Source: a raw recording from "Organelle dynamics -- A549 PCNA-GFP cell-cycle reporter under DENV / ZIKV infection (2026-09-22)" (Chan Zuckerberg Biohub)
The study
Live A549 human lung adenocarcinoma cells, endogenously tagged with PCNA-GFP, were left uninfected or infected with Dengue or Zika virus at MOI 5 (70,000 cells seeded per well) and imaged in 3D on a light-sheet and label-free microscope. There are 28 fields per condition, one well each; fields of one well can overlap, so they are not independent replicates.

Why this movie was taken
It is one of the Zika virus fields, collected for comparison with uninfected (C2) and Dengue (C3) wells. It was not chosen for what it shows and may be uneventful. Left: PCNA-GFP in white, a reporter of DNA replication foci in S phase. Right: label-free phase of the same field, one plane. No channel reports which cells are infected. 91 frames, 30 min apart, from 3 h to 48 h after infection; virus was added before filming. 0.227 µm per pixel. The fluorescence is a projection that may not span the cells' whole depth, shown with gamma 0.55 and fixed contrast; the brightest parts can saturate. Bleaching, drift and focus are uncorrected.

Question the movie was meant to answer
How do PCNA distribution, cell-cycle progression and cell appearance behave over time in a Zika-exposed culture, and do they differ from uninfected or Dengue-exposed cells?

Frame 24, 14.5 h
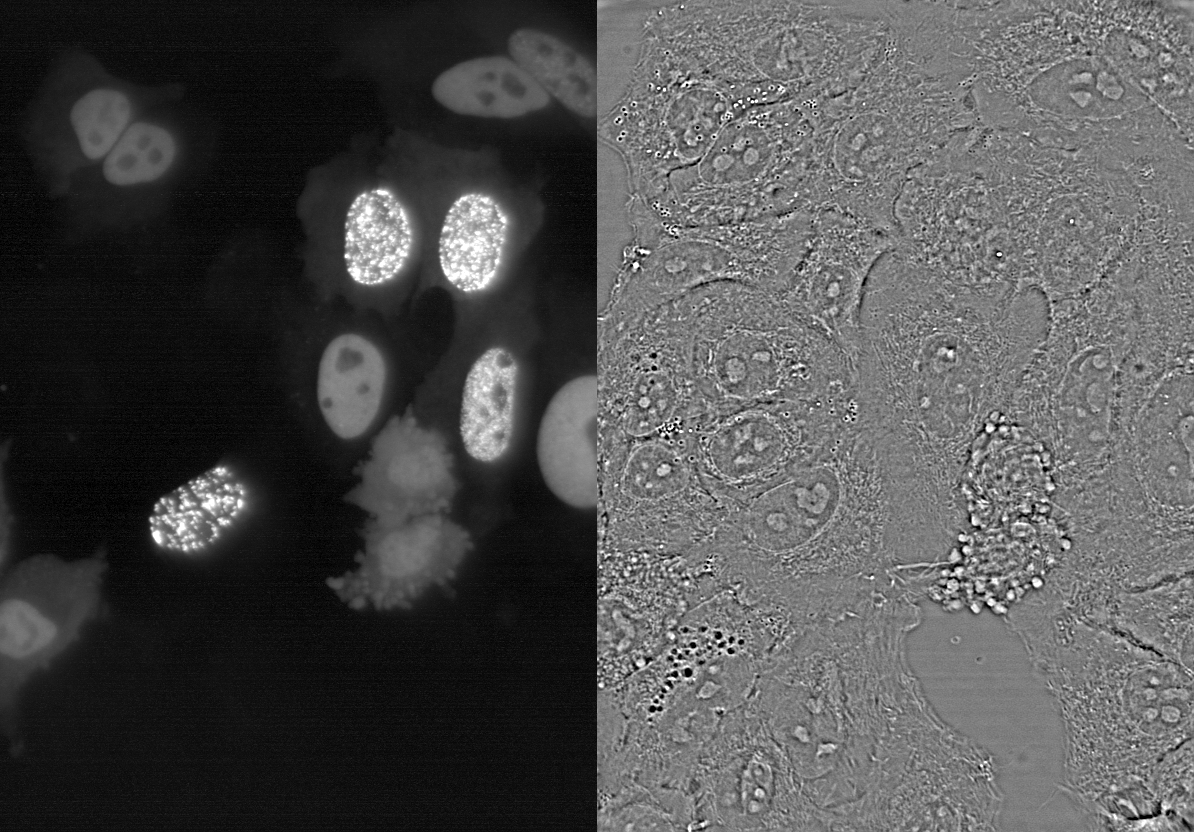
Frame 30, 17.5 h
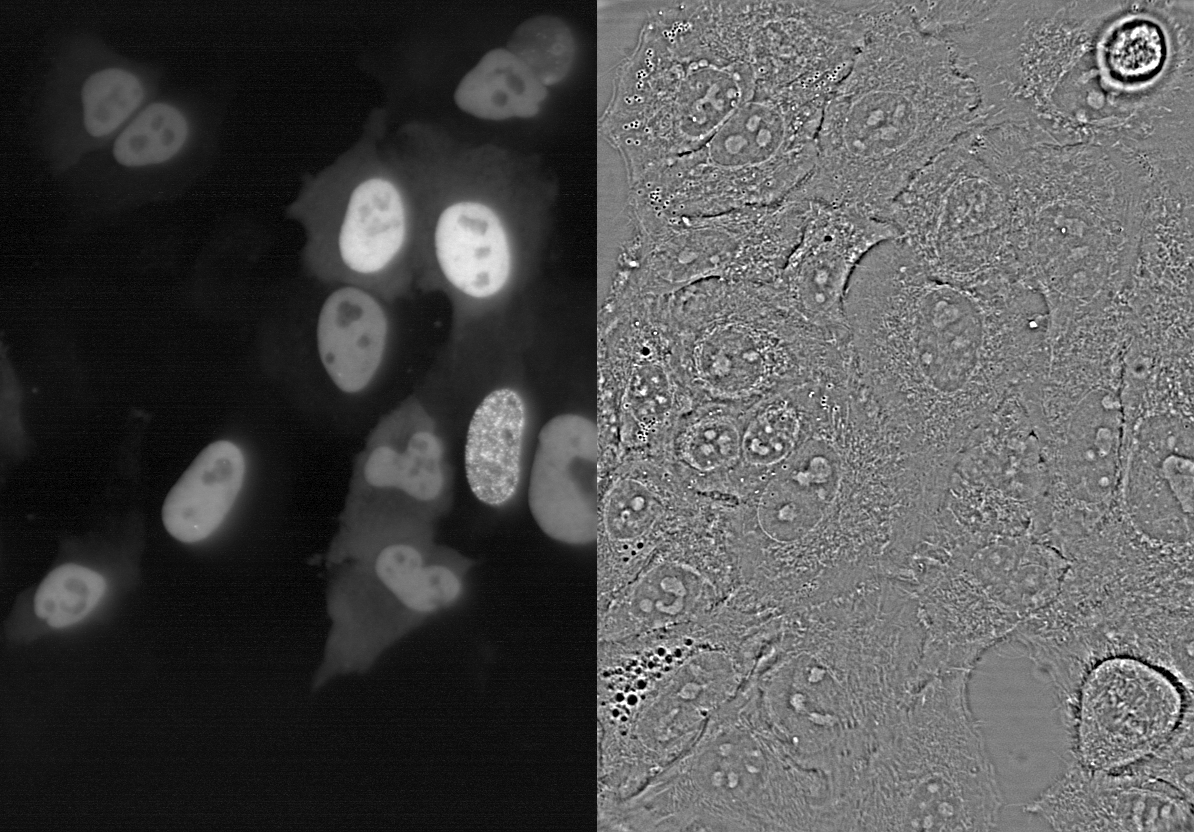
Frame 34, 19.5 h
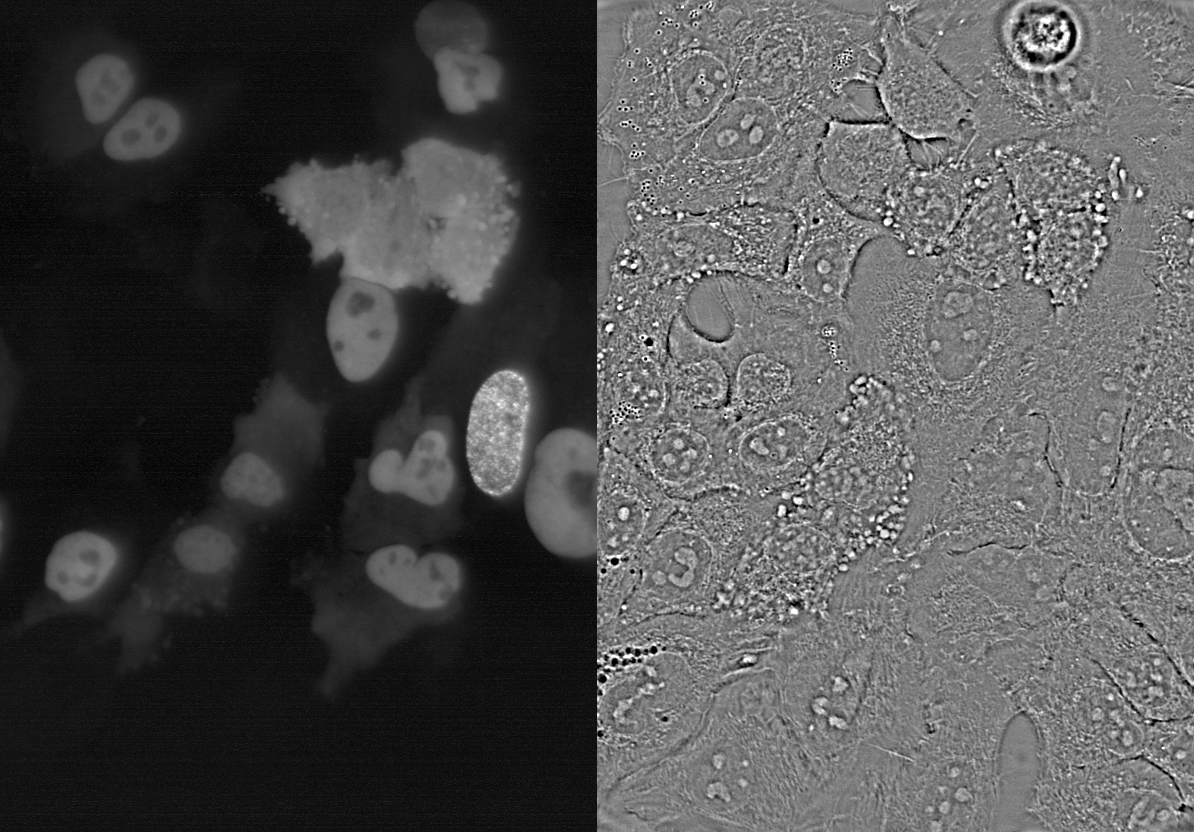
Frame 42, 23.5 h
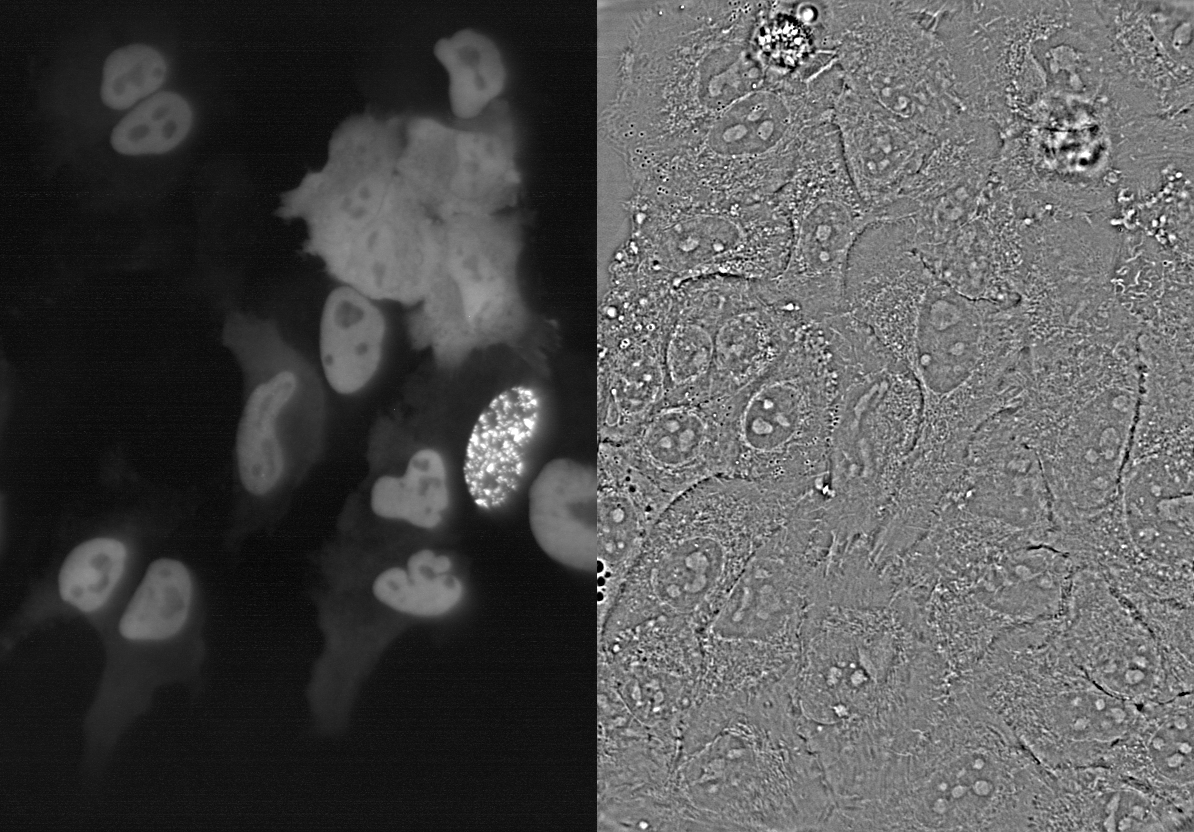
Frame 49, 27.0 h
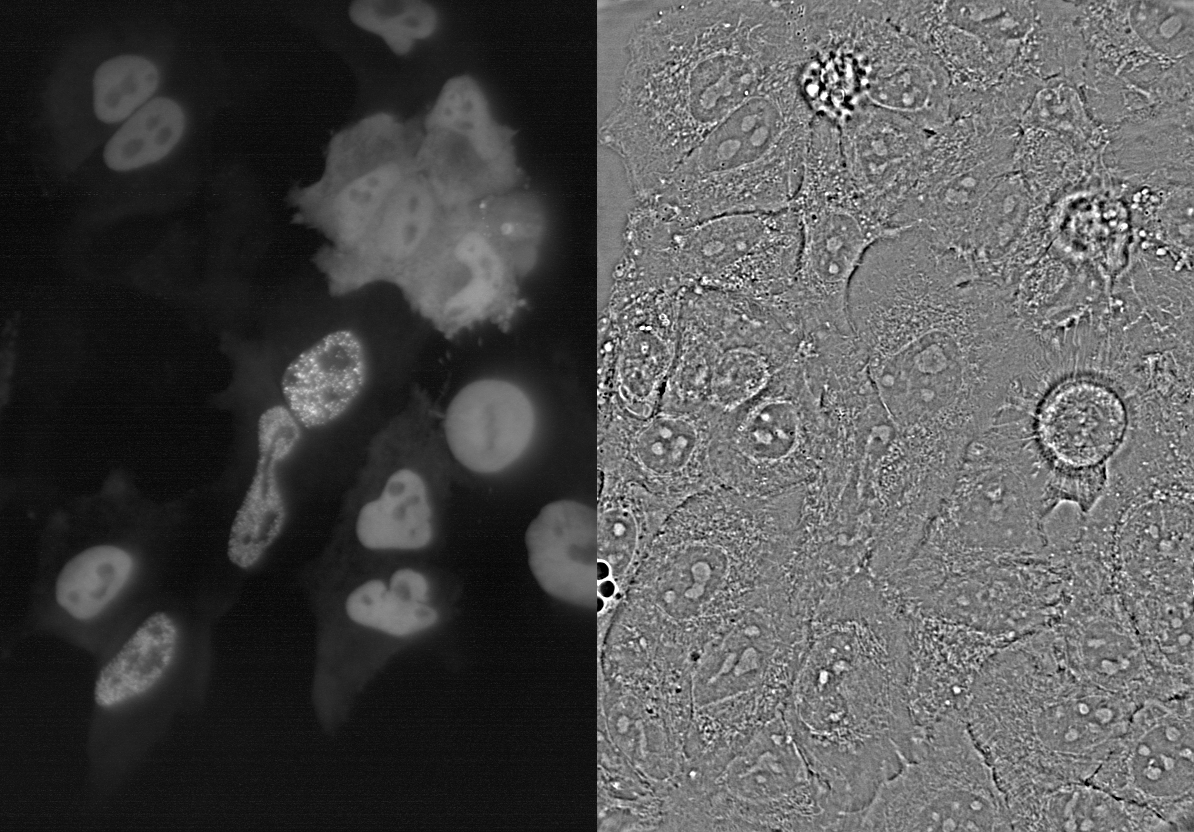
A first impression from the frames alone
S phases failed in cells that had divided on camera, while most cells that had not yet divided completed S phase. Sorting the replicating cells by whether their birth was filmed gives a split the notes did not draw. Seven cells present from the start reached late-S clusters and released PCNA: the left-edge cell, lobed mother, lower-left oval, bright pair, elongated cell and central cell. All four filmed daughters that started S and had time to finish instead lost their foci without bright late clusters, then died. The central cell began S at 27 h and finished near 43.5 h beside failing neighbours, so time after exposure or focus alone does not explain the split. It may be that passing through mitosis under exposure makes the next S phase fragile, for example through inherited under-replicated DNA, depleted nucleotides or histones, or a longer-established infection. The upper-left nucleus is an exception, since it faded without a filmed birth. The four failures come from only three mothers, two are sisters, and accumulated light dose is a rival. Two daughters that entered S at 43.5-44 h are unresolved.

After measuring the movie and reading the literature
Some Zika-exposed cells die while copying DNA
In four Zika-exposed fields 8 of 27 readable rounds of DNA copying ended in cell death, against 0 of 21 in two uninfected fields, but the proposed rule that only cells born on camera fail did not hold in any of the three other Zika fields.

A549 cells finishing DNA replication gather PCNA into a few bright late clusters, then release it. The first reader saw seven first-generation cells finish this way while four filmed-born daughters failed and died. That count holds in the main movie, with one correction: the elongated sister kept foci until about 1-2 h before death, so it died in S rather than fading first. The lobed daughter is clearest, losing its foci at frame 71 and dying at frame 81.

The test the claim needs, outcome by generation in other fields, came out against the rule. In Zika field C4_0215 both daughters of a filmed mitosis completed S and entered mitosis. In C4_0056 one filmed daughter completed and two died. In C4_0113 the two failures were cells already present at the first frame, and their apparent sisters completed. Those pairs look recently divided, so virus may already have been present at their births; then the two completing sisters are counterexamples.

Across four Zika fields, 2 of 18 first-generation and 6 of 9 filmed-born S phases ended in death (p=0.006). Much of this is timing: most first-generation S phases were already running at 3 h. Among those begun on camera it is 2 of 7 against 6 of 9 (p=0.31), and in the three new fields 2 of 11 against 2 of 5 (p=0.55). Deaths per S-hour after frame 26 still lean towards filmed-born cells, 6 in 122 h (one ambiguous) against 1 in 85 h, so a modest effect remains possible.

The boldest claim kept is a count: 8 of 27 readable S phases ended in death in four Zika fields, and 0 of 21 in two uninfected fields, ten of these filmed-born. Light alone is therefore unlikely, but each condition is one well.

Seen: loss of foci, death, lineages. Untested: infection of each cell, whether death is S-specific, and whether replication failure causes death. I favour infection-linked death that sometimes catches cells in S. Against a simple rise with time, two deaths came at about 15-16 h, and some cells completed late.

The projection may miss part of a nucleus, so brief dimming could be a height change; one Zika nucleus dimmed and recovered, and one uninfected nucleus faded and survived. Projection cannot produce the fragmentation and phase-contrast collapse. Frames 30 min apart could miss a very short late-cluster stage, but every normal completion showed one, apart from that surviving nucleus.

No paper accompanies the data. The nearest opened, PMC9093132, reports DNA damage and mitotic catastrophe in Zika-infected neural progenitors. What remains new is PCNA-scored S-phase outcome in single Zika-exposed A549 cells, not found in four searches. All 28 fields per condition, scored by S start time and generation with antigen staining, would decide it.

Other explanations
1. Passing mitosis under exposure makes the next S phase fragile (first reader). About 20% for a modest effect; the all-or-none form is excluded by the counts. For: 6 of 9 filmed-born against 2 of 18 first-generation S phases die (p=0.006), and the S-hour rates. Against: 3 filmed-born completions, 2 failures with unfilmed birth, p=0.31 once S phases already running at frame 1 are removed. Both C4_0113 pairs look recently divided and may have divided after virus was added; then their two completing sisters are counterexamples too.
2. Primary virus-induced replication stress. About 15%. For: the lobed daughter lost foci about 5 h before death; gradual dimming in several cells; dimming with recovery in one C4_0215 nucleus. Against: no gammaH2AX or fork marker, and the elongated sister kept foci until about 1-2 h before death.
3. Light dose or PCNA tag alone. About 5%. Against: 10 of 10 readable filmed-born S phases complete in uninfected fields. One well, so a well effect or virus-light synergy is untested.
4. Focus, drift, bleaching or projection. About 5% for the whole finding: neighbours stay sharp and the deaths are real, but projection could explain single dimming episodes.

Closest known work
PMC9093132 (opened by keyword passages) is the nearest: Zika in human neural progenitors causes DNA damage without Chk1/Chk2 checkpoint activation, unscheduled mitotic entry and mitotic catastrophe. Same: Zika disturbs genome maintenance in cycling cells and they die. Differs: neural progenitors, failure at mitosis, and the passages returned show no PCNA time-lapse. Left as new: single-cell S-phase outcomes scored by PCNA in Zika-exposed A549 cells, including apparent sisters with opposite fates.
Not opened, abstract openings only: PMC5180086 (mitotic abnormalities and apoptosis in progenitors); PMC7349056 (A549 death and RIG-I); PMC13288479 (vesicle clustering beside the nucleus in A549); PMC9606669 (Zika, double-strand breaks and DNA-PKcs); PMC10359942 (daughter fate set by mother-cell glucose withdrawal, no virus).

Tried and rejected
All-or-none generation split (broken in all three other Zika fields). Light dose alone (uninfected daughters complete). Global focus or bleaching (neighbours sharp). Fading alone as failure (one C4_0215 nucleus dimmed and recovered; one uninfected nucleus faded and survived). A perinuclear gap as a common mark of failing cells: present in C4_0113 cell 9, not seen in the main lobed daughter. Automatic tracks broke at crossings and mitoses, so lineages and outcomes were read by eye, unblinded, on crops.

